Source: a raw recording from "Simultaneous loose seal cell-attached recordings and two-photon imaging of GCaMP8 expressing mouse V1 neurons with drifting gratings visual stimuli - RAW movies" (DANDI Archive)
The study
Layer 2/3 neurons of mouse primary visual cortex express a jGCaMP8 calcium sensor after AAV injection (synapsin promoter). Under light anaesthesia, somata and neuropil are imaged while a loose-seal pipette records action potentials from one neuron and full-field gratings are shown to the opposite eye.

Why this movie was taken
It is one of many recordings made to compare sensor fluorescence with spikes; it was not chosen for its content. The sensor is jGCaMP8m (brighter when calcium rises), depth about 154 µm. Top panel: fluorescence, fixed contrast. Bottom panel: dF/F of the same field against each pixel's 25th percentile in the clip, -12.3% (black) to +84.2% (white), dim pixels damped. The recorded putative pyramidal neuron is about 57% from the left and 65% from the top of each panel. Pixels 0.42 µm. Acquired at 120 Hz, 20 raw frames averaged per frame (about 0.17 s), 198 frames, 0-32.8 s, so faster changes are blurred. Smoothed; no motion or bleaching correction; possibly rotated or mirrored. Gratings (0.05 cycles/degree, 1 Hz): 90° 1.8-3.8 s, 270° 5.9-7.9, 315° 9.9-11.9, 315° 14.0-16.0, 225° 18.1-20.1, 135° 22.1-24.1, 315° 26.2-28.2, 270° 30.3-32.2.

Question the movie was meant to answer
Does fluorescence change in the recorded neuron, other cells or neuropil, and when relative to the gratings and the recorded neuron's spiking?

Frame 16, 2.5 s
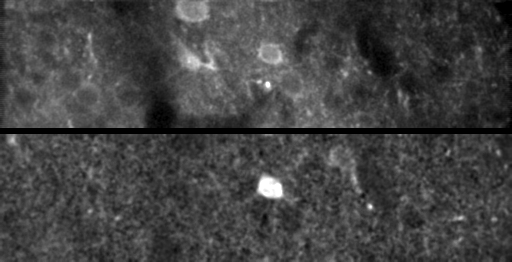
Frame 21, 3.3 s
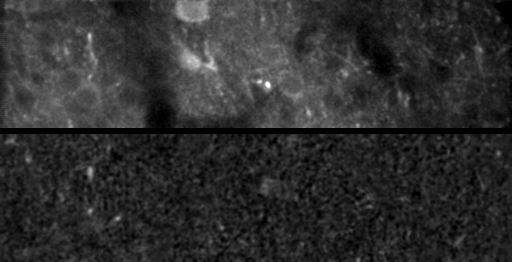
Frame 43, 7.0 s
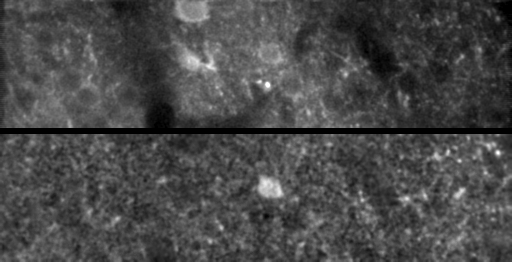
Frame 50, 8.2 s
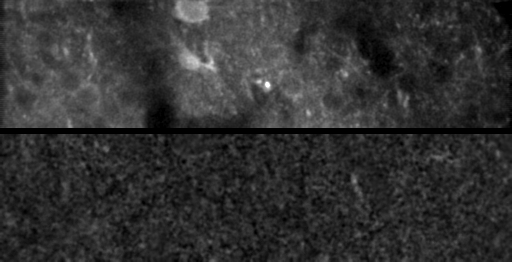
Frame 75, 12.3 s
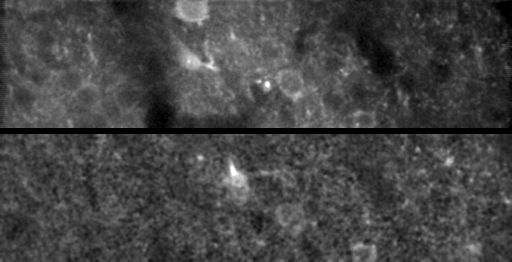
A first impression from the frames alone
A neuron active in the blanks and silent during gratings, possibly suppressed by contrast. Seen: this soma is raised at 0.8 s, 5.5 s, 8.5-10.0 s (clear at 9.3 s), 13.0 s and 17.0-18.0 s. All of these fall between gratings; only a fading residue touches the 90° onset at 1.8 s. It is gone at 10.2 s, just after the 315° grating starts, and its position looks darker than the raised neuropil at 12.3, 15.8 and 26.5 s. The notes called each event spontaneous and did not connect them. Established: some visual cortical neurons fire less when contrast appears. Inference: this may be such a cell, or an interneuron released when local drive falls. Two alternatives: raised neuropil hides small somatic signals during gratings, or the cell crosses the focal plane only in the quiet state.

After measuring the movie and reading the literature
One neuron fires between visual patterns, not during
In one 33-second movie, one neuron at the picture's edge lit up in five of eight grey-screen pauses and showed no detectable activity beyond the first half second of any of eight moving-stripe stimuli, but its own roughly four-second rhythm matches the stimulus cycle, so coincidence cannot be ruled out.

Two things limit this finding from the start. The cell's other movies are not available, so repetition could not be tested; and the tests that keep the cell's own timing do not reach significance (p=0.20-0.29).

What is seen is one neuron at the lower left edge, a genuine and stably focused soma with a process. After registration (shifts -0.6 to +0.3 px), a fixed mask and neuropil regression, it has clear bouts in 5 of 8 grey periods, at 0.5, 5.2, 8.5-10, 12.8 and 17-18.5 s, and none in 8 of 8 gratings from half a second after onset. That silence holds for neuropil slopes from 0.4 to 1.0. Bright neuropil does not hide normal events: injected copies as large as the weakest real one were always recovered, though events below about 40 counts mostly would not be. Movement and focus explain a tenth of the variance. Averaging 20 raw frames blurs timing by 0.17 s and dilutes brief single-spike events, so it could hide sparse firing in gratings, but could not create bouts lasting 0.6 s or more. The 33 s excerpt, by contrast, could produce the pattern by sampling only a few cycles. The dF/F display does exaggerate darkness against bright neuropil.

The first reader's account needs narrowing. A fresh rise falls at the 18.1 s grating onset and one bout runs into a grating. The cell is nearly silent after 18.5 s even in blanks, so its last three quiet gratings carry little weight. A fall below baseline is undetermined, because it depends on the neuropil slope.

Is it suppression by contrast? Under random placement of bouts the bias is unusual (p=0.012; Fisher p=0.026), also after allowing for choosing among 34 regions (0.015) or 85 (0.030). But these tests assume bouts fall independently. This cell's bouts recur every 3.3-4.6 s, close to the 4.05 s stimulus cycle, and 5 of 25 stimulus phases would look as clean. Either gratings pace the cell or a private rhythm happens to match. I hold the two about equal. None of 51 regions in five other fields shared the bias.

The passages of the source paper I searched count cells whose signal rises during stimuli and do not report this. The nearest paper opened, PMC7591255, shows L2/3 VIP neurons silenced by high-contrast gratings. Cell type and mechanism here are untested. At best this is one more example of a known class, under light anaesthesia.

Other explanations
1) Chance alignment of a bursting cell with its own rhythm: about 45%. Bout-onset intervals are 3.3-4.6 s against a stimulus period of about 4.05 s; timing-preserving tests p=0.20-0.29. Against: family-wise p of 0.015-0.030, which however assumes bouts fall independently in time.
2) Small events masked by raised neuropil in gratings: about 5% for events of the observed size (63 counts or more always found); events below about 40 counts would mostly be missed.
3) Lateral or axial motion: under 3%. Dark nucleus visible throughout; focus correlation 0.950 in events against 0.956 in quiet blanks, a small difference in the wrong direction for a cell sharpening into focus but not zero.
4) Off-response, rebound or anaesthetic state alternation: about 2% as a separate account and not separable here. Delays after offset vary from 0.6 to 1.2 s; residual against distant neuropil is r=-0.23 overall and -0.08 outside late gratings.

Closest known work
Nearest: PMC7591255 (opened). L2/3 VIP neurons of mouse V1 are suppressed below baseline by high-contrast full-field gratings (2 s gratings, 1 s grey) and have high spontaneous activity; it says 1-5% of neurons have long been reported as suppressed-by-contrast and names VIP cells as a major source, citing de Vries et al. 2020 (not opened). Same: mouse V1, two-photon, blank activity stopped by gratings. Differs: many trials and Cre-defined types there; one unidentified cell under light anaesthesia and eight trials here. What is left as new: only a possible single example under light anaesthesia; I did not find that condition in the few searches run.
PMC6098074 (opened by keyword): calretinin interneurons in mouse V1 are less surround-suppressed; passages returned show no suppression by contrast.
PMC4338011 (opening only): spontaneous correlations in V1 rise under isoflurane; context only.

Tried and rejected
Movement or focus as cause: rejected. Masking of normal-sized events: rejected by injection. My first view that the corrected signal has no dip in gratings was withdrawn: it depends on the neuropil slope. My first view that the cell fails multiple-comparison correction (p 0.0033 times 34) was also withdrawn: a family-wise simulation gives 0.015 and 0.030. A first centre-surround scan showed several blank-only ROIs, e.g. 4 of 4 bouts at (472,115) and (135,84) in the main movie and 6 of 6 at (438,45) in rec_15986829; that filter is biased because neuropil rises in gratings, and after per-ROI regression none of these was significant. Weak rises near 20.5, 25.8 and 28.8 s as further events: rejected, no soma shape (r 0.28, 0.12, -0.43).

